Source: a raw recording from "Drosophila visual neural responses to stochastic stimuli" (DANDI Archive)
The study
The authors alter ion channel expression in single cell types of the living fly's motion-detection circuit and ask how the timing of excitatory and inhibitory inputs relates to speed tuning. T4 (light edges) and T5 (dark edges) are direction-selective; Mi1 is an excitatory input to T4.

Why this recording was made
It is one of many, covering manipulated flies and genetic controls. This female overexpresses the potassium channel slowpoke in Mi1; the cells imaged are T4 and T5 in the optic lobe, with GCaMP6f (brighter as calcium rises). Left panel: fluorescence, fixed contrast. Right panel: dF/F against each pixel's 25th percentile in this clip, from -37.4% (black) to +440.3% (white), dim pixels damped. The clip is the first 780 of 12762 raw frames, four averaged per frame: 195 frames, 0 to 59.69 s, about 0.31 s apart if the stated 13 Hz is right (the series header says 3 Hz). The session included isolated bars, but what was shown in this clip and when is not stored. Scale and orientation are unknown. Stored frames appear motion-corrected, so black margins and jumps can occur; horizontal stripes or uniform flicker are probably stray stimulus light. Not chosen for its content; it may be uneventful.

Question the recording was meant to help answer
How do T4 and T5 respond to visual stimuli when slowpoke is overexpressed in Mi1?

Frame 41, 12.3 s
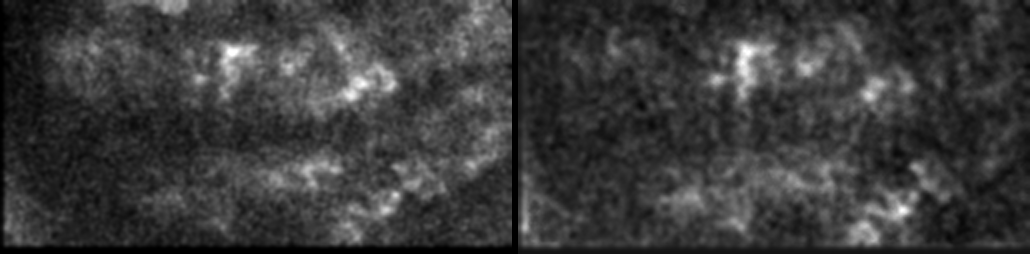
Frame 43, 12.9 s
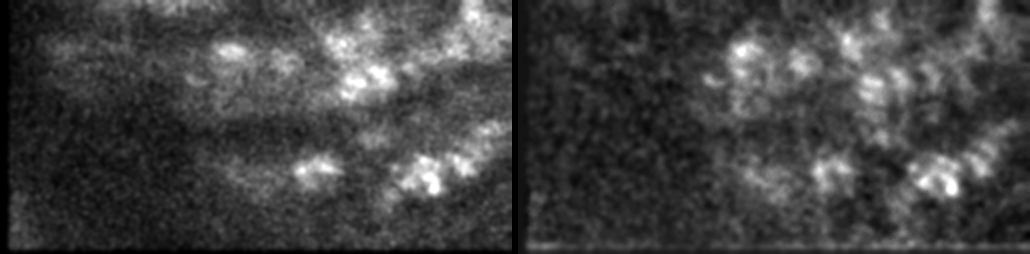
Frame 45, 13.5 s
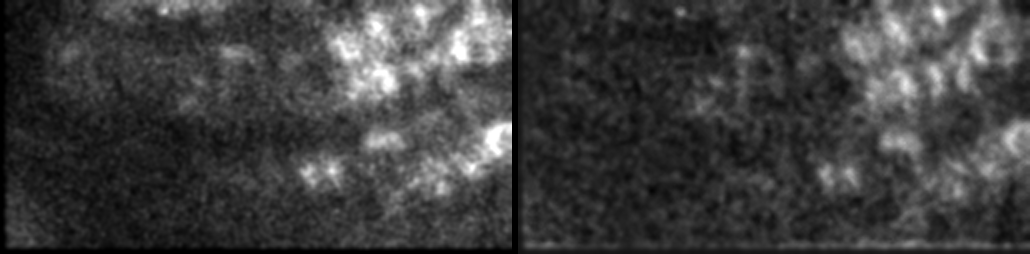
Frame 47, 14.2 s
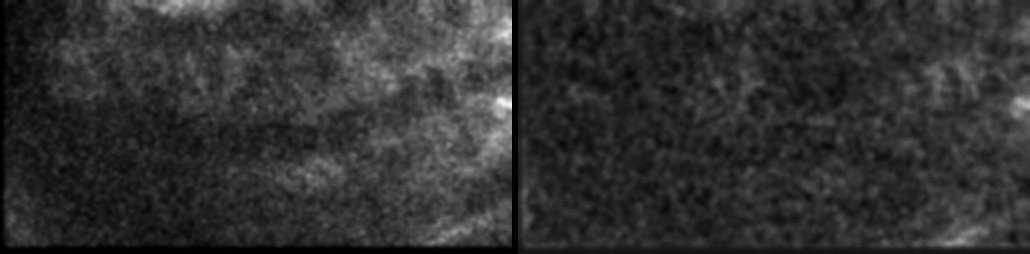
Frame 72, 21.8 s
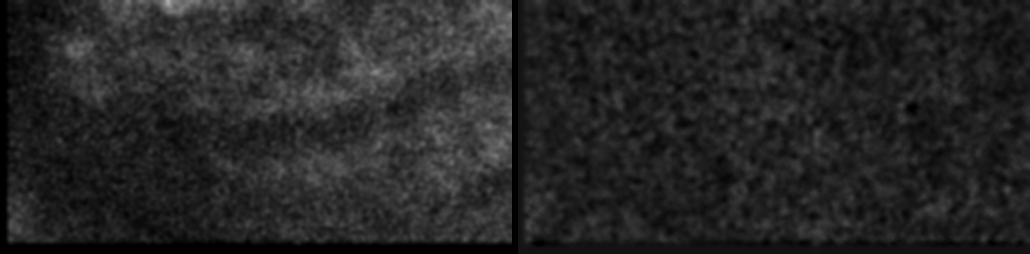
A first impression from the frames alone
The same T4/T5 ensemble lights up in waves running in opposite directions. Seen: at 12.3 s, during a wave toward the side where the lower edge curves up, and at 34.8 s, during the reverse wave, almost the same set is active: a T-shaped cluster with satellite spots, the curved mid-band group and a lower-band spot. Established: individual T4 and T5 cells prefer one of four directions, and lobula plate layers separate these subtypes, whereas their dendrites in medulla and lobula are intermingled. Inference: if the matched sites really are the same processes, either opposing subtypes are mixed below the resolution (dendrites, or a plane cutting several layers), or some processes are less direction-selective than expected. The first would change the notes' reading of the bands as lobula plate layers. The second would matter for Mi1 slowpoke, since altered Mi1 timing could weaken selectivity.

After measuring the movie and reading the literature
Same motion-cell patch answers two opposite sweeps
In one fly, three small patches of motion-detecting nerve processes lit up about equally during two waves of activity that crossed the tissue in opposite orders; mixing of differently tuned cells within each patch is the most likely reason, but that was not shown.

First, what could not be tested: the stimulus log, an anatomical stack, single cells and repeated trials are all missing, so the cause is open. A check for mixed processes gave no support at two of three sites.

T4 and T5 cells each prefer one direction. Terminals are sorted by direction into lobula plate layers; dendrites lie in medulla and lobula. The first reader saw three sites, a T-shaped cluster, a curved group and a lower spot, active during two waves of opposite order.

That is seen at 3 of 3 sites, in one fly and one pair of waves. At frames 41 and 114 local patterns match (r 0.86, 0.79, 0.79), with Dice 0.75, 0.59 and 0.69, each above every displaced template. Waves A and H light other pixels in the T box. Resting anatomy explains part of the lower spot. Amplitudes are near equal (index 0.12, -0.09, -0.03). Across the whole field, however, B and E maps correlate only 0.10-0.41, so the match is local.

The order is opposite by peak (r -0.66) and centre of mass (-0.73), but weakly by onset (-0.39), because E starts early on the left. E is a composite: 0.64 A plus 0.59 B. Within the T box it runs through A's pixels at frames 109-110 and B's at 113-115. The B-like part thus comes late, as a right-to-left wave predicts.

Of five other flies, four show reversed timing. Shared fine structure is clear in one (CT1 cacophony RNAi), intermediate in two and marginal in two. Nothing ties it to Mi1 slowpoke.

Pooling of oppositely tuned processes remains the likeliest cause, at about 50%. If subtypes were mixed at pixel scale, the B:E ratio map should repeat in independent frames. It did so in the curve (0.55, 0.38) but not in T (0.23, 0.12; null 0.12) or the lower spot. Finer mixing would escape this test, and so would genuinely weak selectivity (about 25%). A different or two-part stimulus takes about 20%, artefact 5%. T and the lower spot respond weakly to D and G, although D sweeps like B. Polarity selectivity is a guess.

The nearest paper opened, PMC5582866, reports selectivity near 0.8 and the arrangement that predicts mixing. What remains new is a local, near-equal response to two opposite waves. Four-frame averaging and smoothing could blend neighbours and create two-way pixels, but could not reverse peak order. The source paper could not be opened. The observation stands; its reading is probably ordinary.

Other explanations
1. Weakly direction-selective processes (about 25%). For: equal amplitudes; no reproducible B:E heterogeneity in T or lower spot (2 of 3 sites). Against: pixels cannot isolate cells; published selectivity about 0.8. Within this, Mi1 slowpoke as the cause is at most about 5%: the clearest repeat is a CT1 cac RNAi fly and the three Mi1-slo flies range from clear (this one) to marginal. No genotype test is possible with these numbers.

2. B and E are not one stimulus reversed (about 20%). For: E is a mixture of A and B (R2 0.60); onset order reverses only weakly (-0.39) and the left starts early; in this fly the co-directional pair B-D shares less local structure (0.49) than B-E (0.67). Against: in T the A-like part of E is early and the B-like part late, in step with the peak order 110/113/115 from right to left; reversal in 4 of 5 other movies.

3. Artefact (about 5%). Against: shifts at most 0.5 px at the key frames; A/H light different pixels; T survives regression on resting fluorescence. For: lower-spot match partly anatomical (0.75 to 0.41).

4. Adjacent non-overlapping processes (the reader's refuter): not seen in 3 of 3 sites at pixel scale; finer separation remains possible.

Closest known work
Nearest: PMC5582866 (opened, passages). Haag et al. 2017: T4 dendrites in proximal medulla, T5 dendrites in lobula, four of each per column, terminals in four layers by direction, selectivity about 0.8 to gratings and edges. Same: the arrangement that predicts mixing. Differs: selectivity measured per layer, stimuli known. Left as new: only the near-equal response of three local patches to two opposite waves in this clip.

PMC13211874 (opened, passages): blocking C2 or C3 reduces T4/T5 direction selectivity and raises non-preferred responses; C2 acts on Mi1. Same: altered upstream circuit can weaken selectivity. Differs: manipulation, single terminals, known stimuli.

PMC5047565 (opened, passages): terminals activate in sublayers by cardinal direction; regions for 45-degree backward-downward motion rarely overlap upward (5.6%) or frontward (3.0%) regions. Differs: terminals, coarse regions, no equal two-way patch.

Seen only as search hits, not opened: PMC12724164, PMC7240302.

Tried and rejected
- Registration: key-frame shifts at most 0.5 px; other frames moved up to about 9 px and frame 42 sits about 5 px off frame 41, so those were aligned before comparison.
- Resting anatomy: rejected for T and curve, partly true for the lower spot.
- Generic activation: rejected by A/H.
- Pixel heterogeneity as proof of mixing: not supported in T or lower spot, supported in the curve.
- Mi1 slowpoke specificity: not supported.
- Projection, averaging, excerpting: the T match is on single display frames, not projections, so projection did not make it. Each display frame averages 4 raw frames and is smoothed, which can blend neighbouring or out-of-focus processes and hide sub-pixel separation; it cannot reverse peak order over 5 frames. Maximum projections were used for amplitudes, indices and the A/B/E fit, and inflate overlap. The excerpt (780 of 12762 raw frames) holds one B and one E, so trial reliability is unknown.

